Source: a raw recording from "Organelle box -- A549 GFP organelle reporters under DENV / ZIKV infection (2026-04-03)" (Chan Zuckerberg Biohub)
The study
Live A549 human lung adenocarcinoma cells, each well carrying one GFP-tagged organelle marker, were imaged in 3D every 6 h on a spinning-disk confocal under four conditions: two uninfected replicate wells, Dengue virus and Zika virus. With this marker there are 17 uninfected, 8 Dengue and 9 Zika fields. Fields of one well may overlap and are not independent replicates.

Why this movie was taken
It is one field of an uninfected control well (B4), a baseline for the infected wells; nobody chose it for what it shows. Left: GFP-tagged RPL36, a ribosome marker, as a maximum projection that may not span the full cell depth, reduced in size, gamma 0.7, fixed contrast; the brightest parts can saturate. Right: label-free phase of the same field, one plane. There are only 4 frames, at 0, 6, 12 and 18 h after the first; cells can move, divide or detach unseen between them. 0.352 µm per pixel. No channel reports infection, virtual-stain predictions are not shown, and bleaching, drift and focus are uncorrected.

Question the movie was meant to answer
Without virus, how do the distribution and brightness of the RPL36 signal, and the shape and number of the cells, compare across the four time points?

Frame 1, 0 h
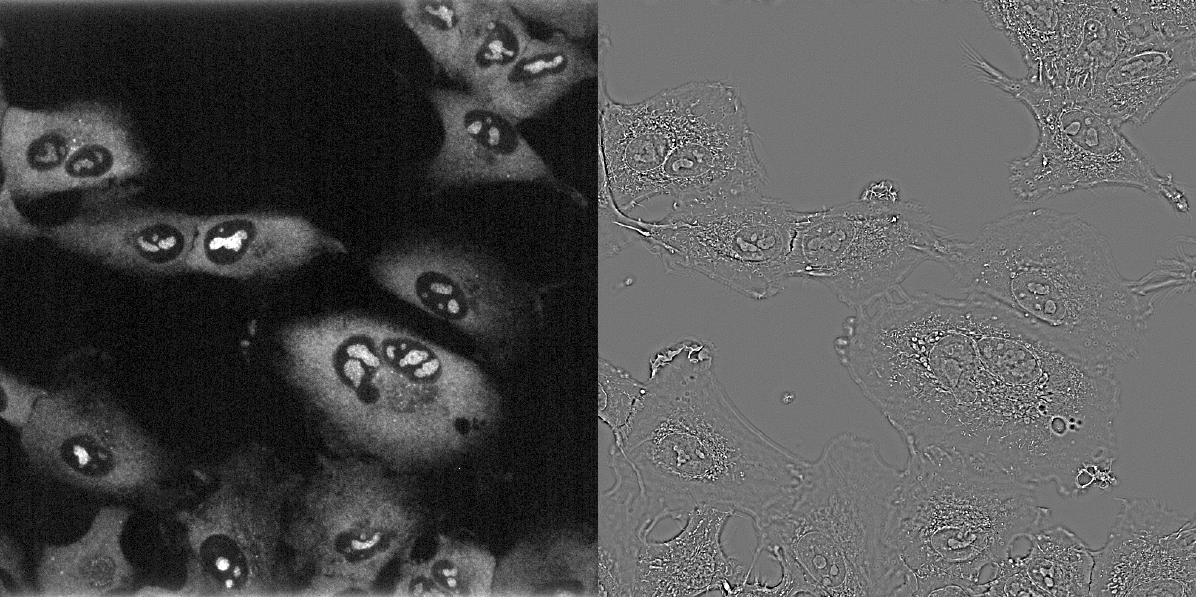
These A549 lung carcinoma cells are building ribosomes and supplying them to the cytoplasm, and the GFP tag on RPL36, a large-subunit protein, marks both ends of that route. From other work, RPL36 is made in the cytoplasm, imported into the nucleus and assembled with rRNA into pre-60S particles in the nucleolus. These particles leave through nuclear pores and mature into subunits that join 40S for translation. Here RPL36 fills the nucleoli, is sparse in the surrounding nucleoplasm and spreads through the cytoplasm, as expected if particles cross the nucleoplasm quickly. The signal cannot separate free protein from assembled subunits, or show the rate of synthesis.

Nearly all clearly seen nuclei hold one to several large, often lobed nucleoli, which phase also resolves, so these cells are in interphase. One cell near the lower edge differs: it has no compact nucleolus, RPL36 invades its nuclear region at about three quarters of the cytoplasmic level in a faint granular ring, and phase shows neither nuclear outline nor nucleoli. It is probably entering or leaving mitosis, when nucleoli come apart and most nucleolar proteins leak into the cytoplasm (PMC7397901), although cytoplasm overlying the nucleus could look similar. The largest cell appears binucleate, and RPL36 is lower and patchy beside its paired nuclei, probably where Golgi and vesicles exclude ribosomes. Marker level differs between cells, perhaps through expression or thickness. The cells are flat, well spread and subconfluent, with thin lamellae facing open substrate. This uninfected field sets the baseline: whether nucleolar form, nucleolar-to-cytoplasmic balance, cell shape and number hold over 18 h without virus.

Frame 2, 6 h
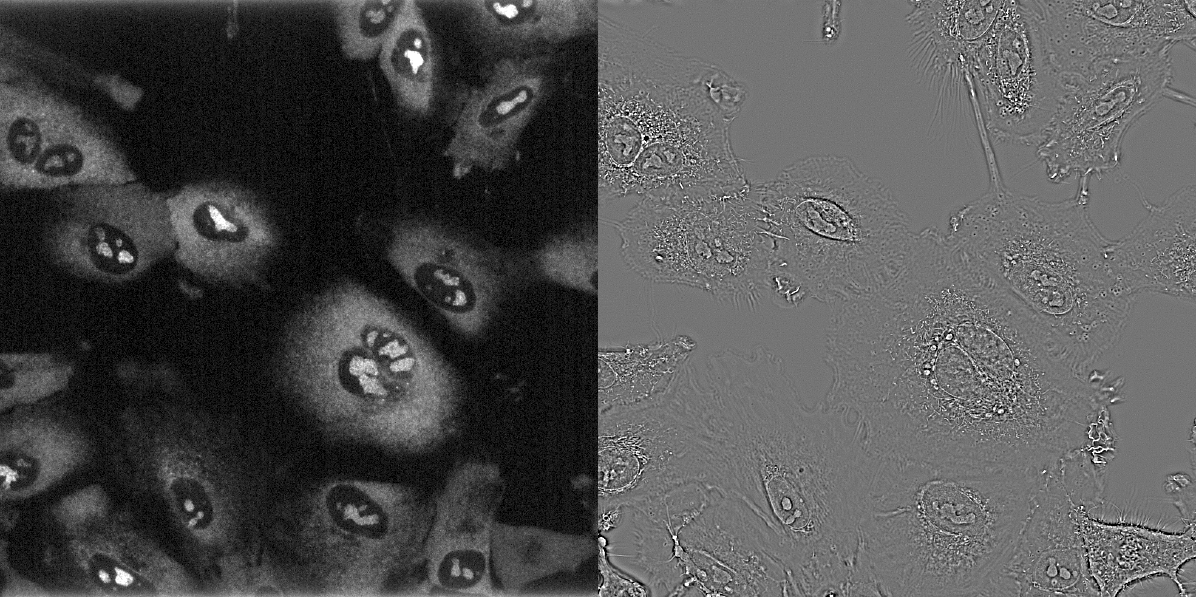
Most cells keep their ribosome supply route intact while they crawl and reshape: RPL36 still concentrates in nucleoli, stays sparse in the nucleoplasm and fills the cytoplasm. One cell at the lower right has instead probably entered mitosis and dismantled its nucleoli. RPL36 fills it almost evenly, leaving only a faint irregular patch about a fifth dimmer than the cytoplasm, probably the chromosomes, where interphase nucleoplasm falls to about a third. Phase shows no nuclear outline or nucleoli there, and the cell has pulled in its edges while fine retraction fibres still hold the substrate. From other work, nucleoli disassemble in mitosis and most of their proteins leak into the cytoplasm (PMC7397901). Without a DNA marker the stage is unknown.

In the large binucleate cell and its upper neighbour, the nucleoli keep a recognisable number and arrangement, which suggests neither divided unseen. The binucleate cell's nuclei, already touching at 0 h, have turned to lie side by side along a longer shared border, probably through cytoskeletal forces on the nuclear envelopes, and its body has become rounder. The elongated central pair has probably lost its tapered ends: its nuclei have moved from about 24 to 38 µm apart, yet the cells still touch and phase shows broad lamellae around them. Near the top, a cell has fine fibres at its edge and a long process reaches toward the cells below, as expected when adhesions hold while a cell body retracts. Cells crossing the field edge prevent a growth estimate.

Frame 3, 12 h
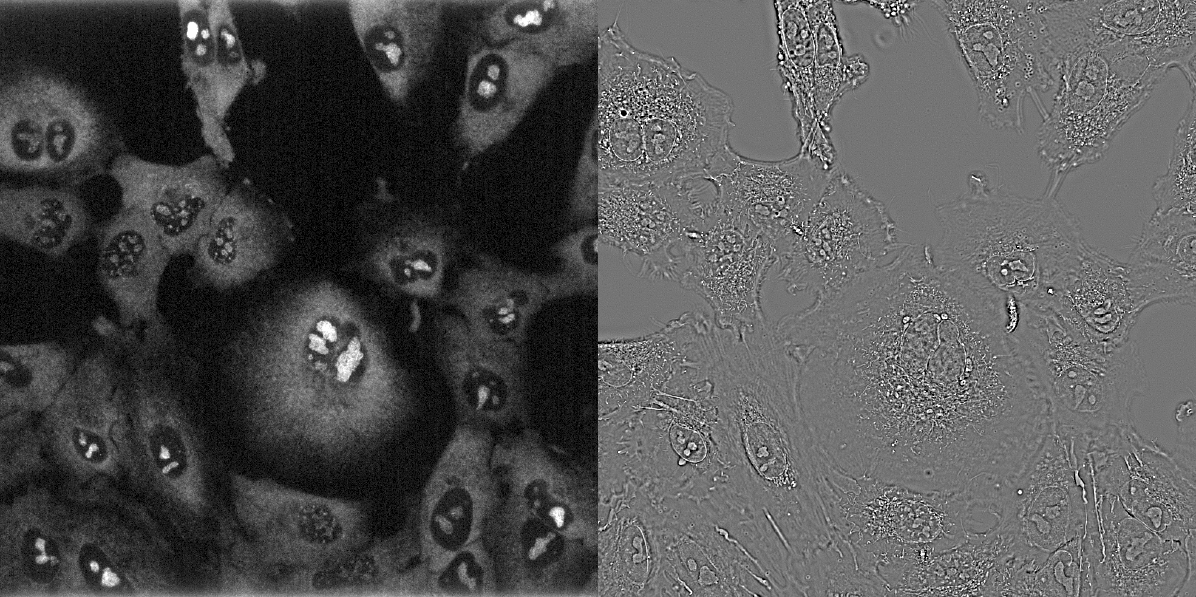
Several cells have probably divided unseen since 6 h and are now rebuilding their nucleoli. Where the elongated central pair lay, four nuclei now sit in smaller touching cells, and the single nucleus below the large cell has become two. These six carry many small, dim RPL36 foci instead of a few large lobes. From other work, nucleoli dissolve in mitosis, re-form at several rDNA sites in early G1 and merge over hours, by fusion or because the chromosome arms carrying rDNA cluster (PMC13726607), so the foci probably mark sister cells at that stage. Nucleolar stress could also fragment nucleoli, but the paired nuclei and the intact nucleoli in neighbours favour division.

The mitotic-looking cell at the lower right is gone, and two abutting nuclei with compact nucleoli lie there, probably its daughters and further along in nucleolar assembly, although arrivals are possible. Farther up the right side, beside the upper neighbour, whose nucleus is now smaller, extra nuclei could be daughters or arrivals; their mature nucleoli do not decide it. Migration certainly adds to the count: a narrow, phase-dense body with two nuclei has come in across the top edge.

The large binucleate cell has not divided: it keeps both nuclei and large nucleoli, about a quarter brighter than at 6 h, and its body spreads more broadly. More RPL36 in the nucleoli or a change in focus could explain the brightness.

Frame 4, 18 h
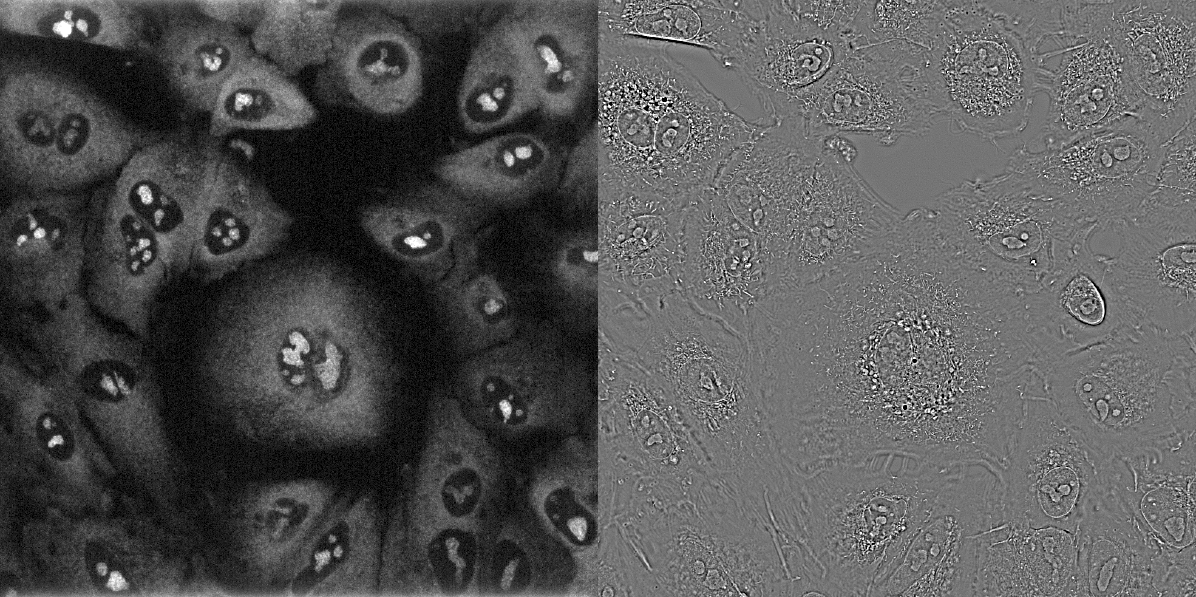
The probable sister cells are completing nucleolar reassembly. In the cluster above the large binucleate cell, and in the pair below it, many dim RPL36 foci have given way to fewer, larger and mostly brighter nucleoli. From other work, early-G1 nucleoli merge as rRNA synthesis resumes, so this recovery strengthens the division reading and weakens lasting nucleolar stress.

The large cell still has not divided, and keeps two nuclei with big lobed nucleoli. Their RPL36 signal has dropped back to about its 6 h level, so the rise at 12 h was temporary and may have been focus. The phase granules that already bordered these nuclei in earlier frames now form a denser ring, probably vesicles and other organelles gathered by microtubules.

Spreading cells and their thin lamellae have closed most of the open substrate, and more nuclei lie around what remains; division and migration could both contribute. To the large cell's right, one cell has a small nucleus and a sharply refractile outline, suggesting local thickening or retraction, but its fate is unclear.

Across 18 h without virus, RPL36 stays nucleolar and cytoplasmic except in cells that are probably dividing, while nucleolar form varies, probably with the cell cycle, a variation the infected wells must be judged against.

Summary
These A549 cells keep a ribosome supply route running while they crawl, spread and probably divide. From other work, RPL36 enters the nucleus, joins pre-60S particles in the nucleolus and leaves to work in the cytoplasm. RPL36 marks both ends of that route at every time point, with little in the nucleoplasm of interphase cells. At 0 and 6 h, most clearly seen nuclei carry large, often lobed nucleoli. The exceptions are a cell near the lower edge at 0 h and, more clearly, one at the lower right at 6 h: nucleoli and nuclear outline are missing and RPL36 spreads through the cell, as expected in mitosis, when most nucleolar proteins leak into the cytoplasm (PMC7397901). By 12 h, the former central pair has probably become four cells and the cell below the large one has become two. These six nuclei hold small, dim foci, consistent with nucleoli re-forming in early G1. By 18 h, many foci have given way to fewer, larger nucleoli, so recovery is under way. The large binucleate cell keeps both nuclei throughout and spreads broadly. Spreading neighbours close most of the open substrate. Division is inferred from RPL36, phase and paired nuclei, because no DNA marker was imaged.

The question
This movie answers it partly. RPL36 remains nucleolar and cytoplasmic in interphase cells in all four frames. Its nucleolar form changes most at 12 h, when foci appear in some cells, and largely recovers at 18 h. Mean signal over the field rises by about a quarter from 0 to 18 h, mainly as cells cover more of it; cytoplasmic signal in the two binucleate cells does not rise. The large cell's nucleoli brighten by about a quarter at 12 h and return by 18 h. Saturation, focus, bleaching and incomplete depth prevent a firm trend in RPL36 amount. Cells stay mostly flat and change between elongated, polygonal and broadly spread forms, and open substrate shrinks from about a third of the field to under a tenth. Visible nuclei number roughly 17 to 20 at 0 and 6 h and 28 to 29 at 12 and 18 h, including partial cells. Division probably contributes to the increase, but at least one two-nucleus body enters from the top, so migration prevents a growth rate. One field cannot represent the well.

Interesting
1. The large cell and an upper-left cell appear binucleate in all four frames, while neighbours probably divide. They could be tetraploid cells held in G1, or simply have long cycles; in human fibroblasts, failed cytokinesis did not by itself arrest cells (PMC554097). Persistence is fairly certain; arrest is a guess. Frequent imaging with a FUCCI cell-cycle reporter and DNA-content measurement would test it.

2. The upper-left binucleate cell has dim nucleoli against its cytoplasm (about 1.1 to 1.6 times at 0 and 6 h), whereas the large one has bright nucleoli (about 2.4 to 3.1 times). Binucleate cells may therefore differ in ribosome assembly. The contrast is moderately convincing, but focus and expression could cause it. Full-depth imaging, 5-ethynyl uridine labelling of new rRNA and fibrillarin staining would separate these.

3. Several neighbours show fragmented nucleoli together at 12 h. Sister cells share a cycle stage, but similar timing in separate families could mean local synchrony or chance. The probable mitotic cell at 6 h, whose likely daughters already have compact nucleoli at 12 h, shows that not all neighbours divide together. Division is probable; synchrony is weakly supported. Imaging every 10 minutes with a DNA marker, tracking lineages across many wells, would test it and time nucleolar merging.

